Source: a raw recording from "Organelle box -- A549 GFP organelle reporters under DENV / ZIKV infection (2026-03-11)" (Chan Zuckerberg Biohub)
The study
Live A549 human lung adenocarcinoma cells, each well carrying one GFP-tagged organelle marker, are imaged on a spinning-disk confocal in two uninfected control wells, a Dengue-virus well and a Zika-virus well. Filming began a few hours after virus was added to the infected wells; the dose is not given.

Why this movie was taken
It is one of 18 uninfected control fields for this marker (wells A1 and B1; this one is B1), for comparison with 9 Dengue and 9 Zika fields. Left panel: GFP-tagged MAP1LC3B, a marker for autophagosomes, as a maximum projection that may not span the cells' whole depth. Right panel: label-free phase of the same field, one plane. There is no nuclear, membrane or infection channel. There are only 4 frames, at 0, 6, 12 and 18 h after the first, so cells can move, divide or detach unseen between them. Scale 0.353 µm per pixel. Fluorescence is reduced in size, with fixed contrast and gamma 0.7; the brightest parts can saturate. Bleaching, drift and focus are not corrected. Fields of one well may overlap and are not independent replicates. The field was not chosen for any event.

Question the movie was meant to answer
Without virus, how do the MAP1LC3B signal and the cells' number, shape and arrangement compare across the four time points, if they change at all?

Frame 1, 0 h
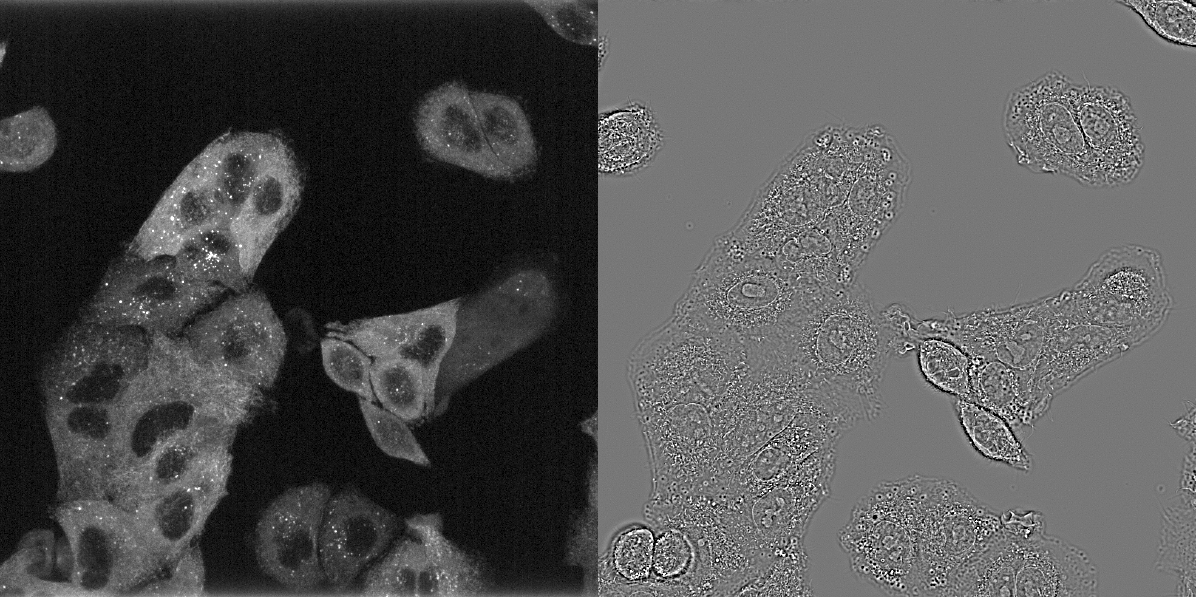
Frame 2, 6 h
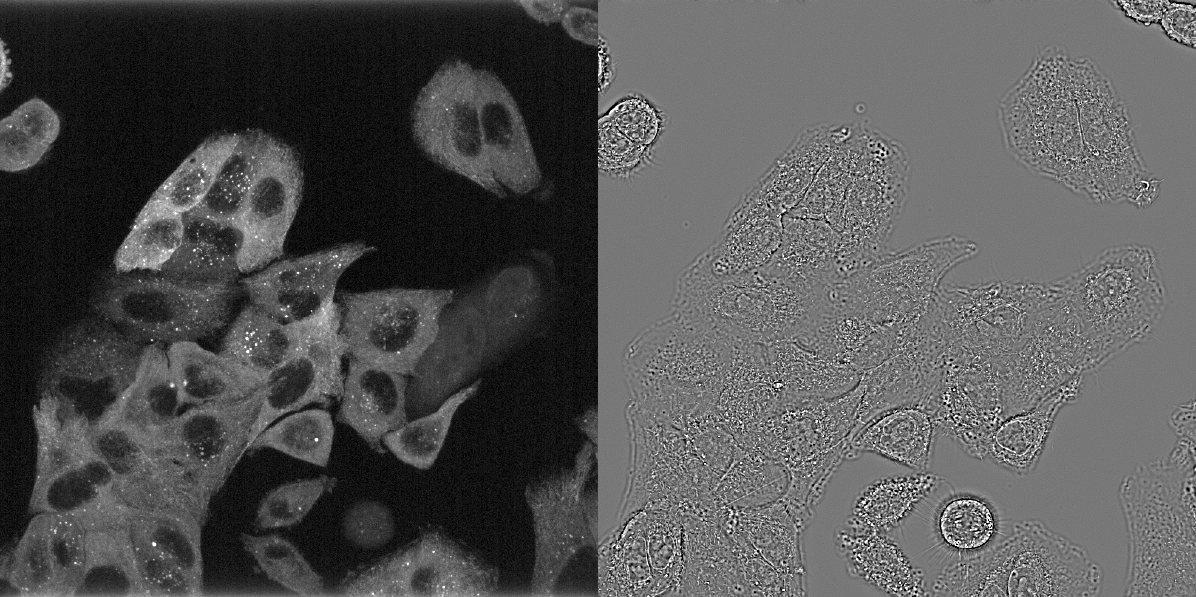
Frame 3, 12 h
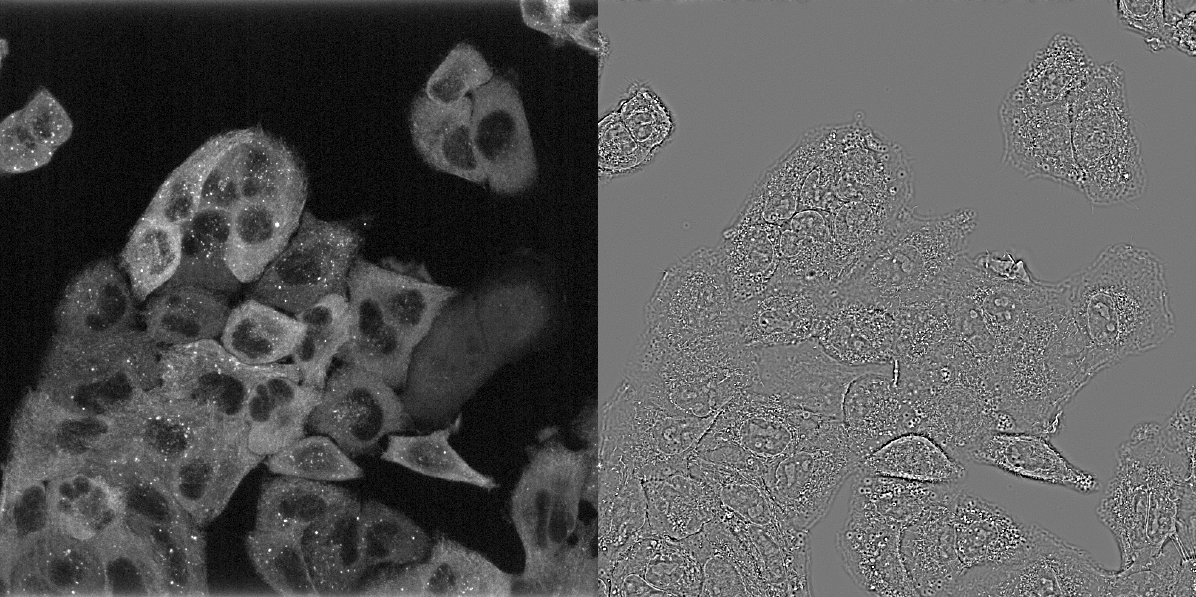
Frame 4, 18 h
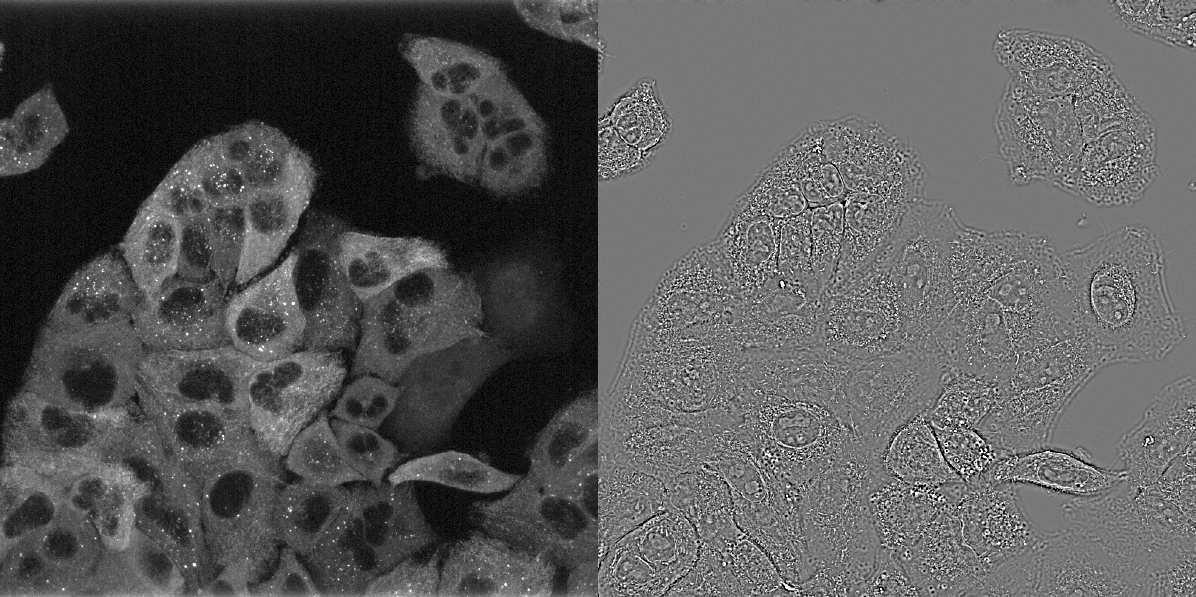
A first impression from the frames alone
Lobed or multiple marker-excluding compartments accumulate in uninfected cells. Seen: most cells at 0 h have one oval dark compartment, although a few outlines are already indented. By 12 and 18 h several cells have two to several lobes or separate dark compartments, and phase shows no large vacuoles there. Other cells at 18 h keep one smooth oval. Inference: these are probably misshapen or fragmented nuclei that arose during filming. Possible causes are faulty mitosis from illumination, reporter or culture stress, or a lineage already prone to instability. It matters because the same change in a Dengue or Zika well could be mistaken for a viral effect.

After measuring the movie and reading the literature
Lobed nuclei often follow division in uninfected cells
In uninfected lung-cancer cells, dark areas that are almost certainly nuclei were split into lobes or pieces after 5 of 10 hand-traced apparent cell divisions, but some were already like that at the first frame, a general rise over time was not shown, and no difference was detected from one Dengue and one Zika field.

What could not be tested comes first. There is no DNA or lamin stain, no imaging between 6-hour frames, and no unilluminated or parental cells. The test of a general rise in control fields came out against it.

LC3B-GFP leaves nuclei dark, so nuclear shape can be read from the gaps. Nuclei in several lobes or pieces are plainly present here, most clearly in all four cells of the upper-right island at 18 h. In other control fields, phase shows rims and nucleolus-like bodies in some such compartments, so calling them nuclei is a strong inference.

Accumulation is weaker. In shuffled scoring, clearly multilobed nuclei went from 2/15 to 10/25 in this movie (p=0.15), but from 4/34 to 5/46 in the other three control fields. All six fields pooled give 8/75 to 23/102 (p=0.046), with sister cells treated as independent and a scorer who had seen the frames. Two A1 sister-like pairs were already subdivided at the first frame, so not all of it arose during filming.

Division is the likeliest occasion. Of ten hand-picked apparent divisions in control fields, five left at least one clearly lobed daughter at the next frame, four left smooth daughters and one was equivocal. Of twenty hand-picked intervals without apparent division, two ended lobed. The difference is marginal (p=0.026; 0.14 if one division is reclassified). Both contrary intervals lie in the very island that prompted the finding: two cells, smooth at 12 h, were lobed at 18 h although another cell's division accounts for the count. Lobing may also pass: two lobed daughters looked rounder six hours later, while other pairs stayed subdivided for at least 12 h.

Could the raw-data handling produce this? A maximum projection cannot create empty gaps, but it can hide lobes in thick cells, draw septa from folded cytoplasm and join overlapping nuclei. Cells flatten with time, so part of the apparent rise may come from that.

The committed reading is a background of nuclear lobation in this A549 reporter line, often following division, at about 0.55. Cause is untested. Light or reporter stress is not excluded, though the frame-one cases argue against light during filming as the only cause. The nearest paper opened, PMC4350100, reports lobulated nuclei at mitotic exit in knockdown HeLa and mentions them in cancer cells. What remains new is a small baseline count. It matters because Zika raises mitotic abnormalities in neural progenitors (PMC5180086), while two infected fields here score 8/31 against 15/71 in controls (p=0.61), too few to exclude a difference. The record says nothing on this.

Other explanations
1) Projection/thickness. A maximum projection cannot invent a cytoplasm-free gap, but it can hide lobes under cytoplasm in thick cells, draw septa from cytoplasm folded above or below an indented nucleus, and make overlapping nuclei look joined. For: smooth-to-lobed change in the island without a needed division; low contrast in thick cells at 0 h. Against: smooth ovals in flat cells followed by lobed daughters; phase rims around separate bodies. About 0.25 as main cause of the apparent rise; likely contributes.
2) Light, culture or reporter stress as main cause: about 0.12. For: strong 488 nm light disturbs RPE1 mitosis (PMC10620154). Against: subdivided pairs at 0 h and no general rise in other controls. Not excluded; no dark or parental control.
3) Unstable local lineage: may explain this field's excess; untested, sisters cluster.
4) Non-nuclear vacuoles: about 0.03; nucleolus-like bodies and rims in phase, but no DNA stain.
5) Virus: not a cause in control wells. At 18 h two infected fields 8/31 vs controls 15/71, p=0.61; too few to exclude an effect of virus.
6) Cell fusion: about 0.02; cell number rises. One stable binucleate cell in the DENV field is compatible with failed cytokinesis or fusion.

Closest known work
Nearest: PMC4350100 (opened). Lobulated nuclei form at mitotic exit/G1 in about 20% of YB-1 knockdown cells; it also says lobulated nuclei occur in cancer cells and after low paclitaxel. Same: lobed nuclei after division. Differs: knockdown in HeLa with envelope markers and fast imaging; here unperturbed A549 LC3B-GFP with 6-h gaps and no DNA label. What is left as new: only the baseline count in this reporter line, and 2 cases of apparent rounding.
PMC5180086 (opened): Zika raises abnormal mitoses and micronuclei over mock in neural progenitors; shows why the baseline matters. Differs: cell type, H2B marker, 10-min imaging.
PMC10620154 (opened): strong light prolongs RPE1 mitosis; passages read do not report lobed nuclei.
PMC8718804 (opened): blue light gave no significant mitotic delay in PC3.
PMC7502055 (not opened, abstract): most etoposide-induced micronuclei persist in HeLa.
PMC11379398 (not opened, abstract): nuclear reassembly defects in Drosophila.

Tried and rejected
Automated solidity: contaminated, carries no weight either way. "Most arose during filming": narrowed, because subdivided pairs exist at 0 h. General accumulation: not supported outside this field and two others. Virus-control difference: none detected, low power. Two candidate division sites (events 5 and 8) were left out of the 10 as unclear. A final literature search on A549 nuclear shape could not run, search limit reached. One statistics script failed on syntax and was rerun.

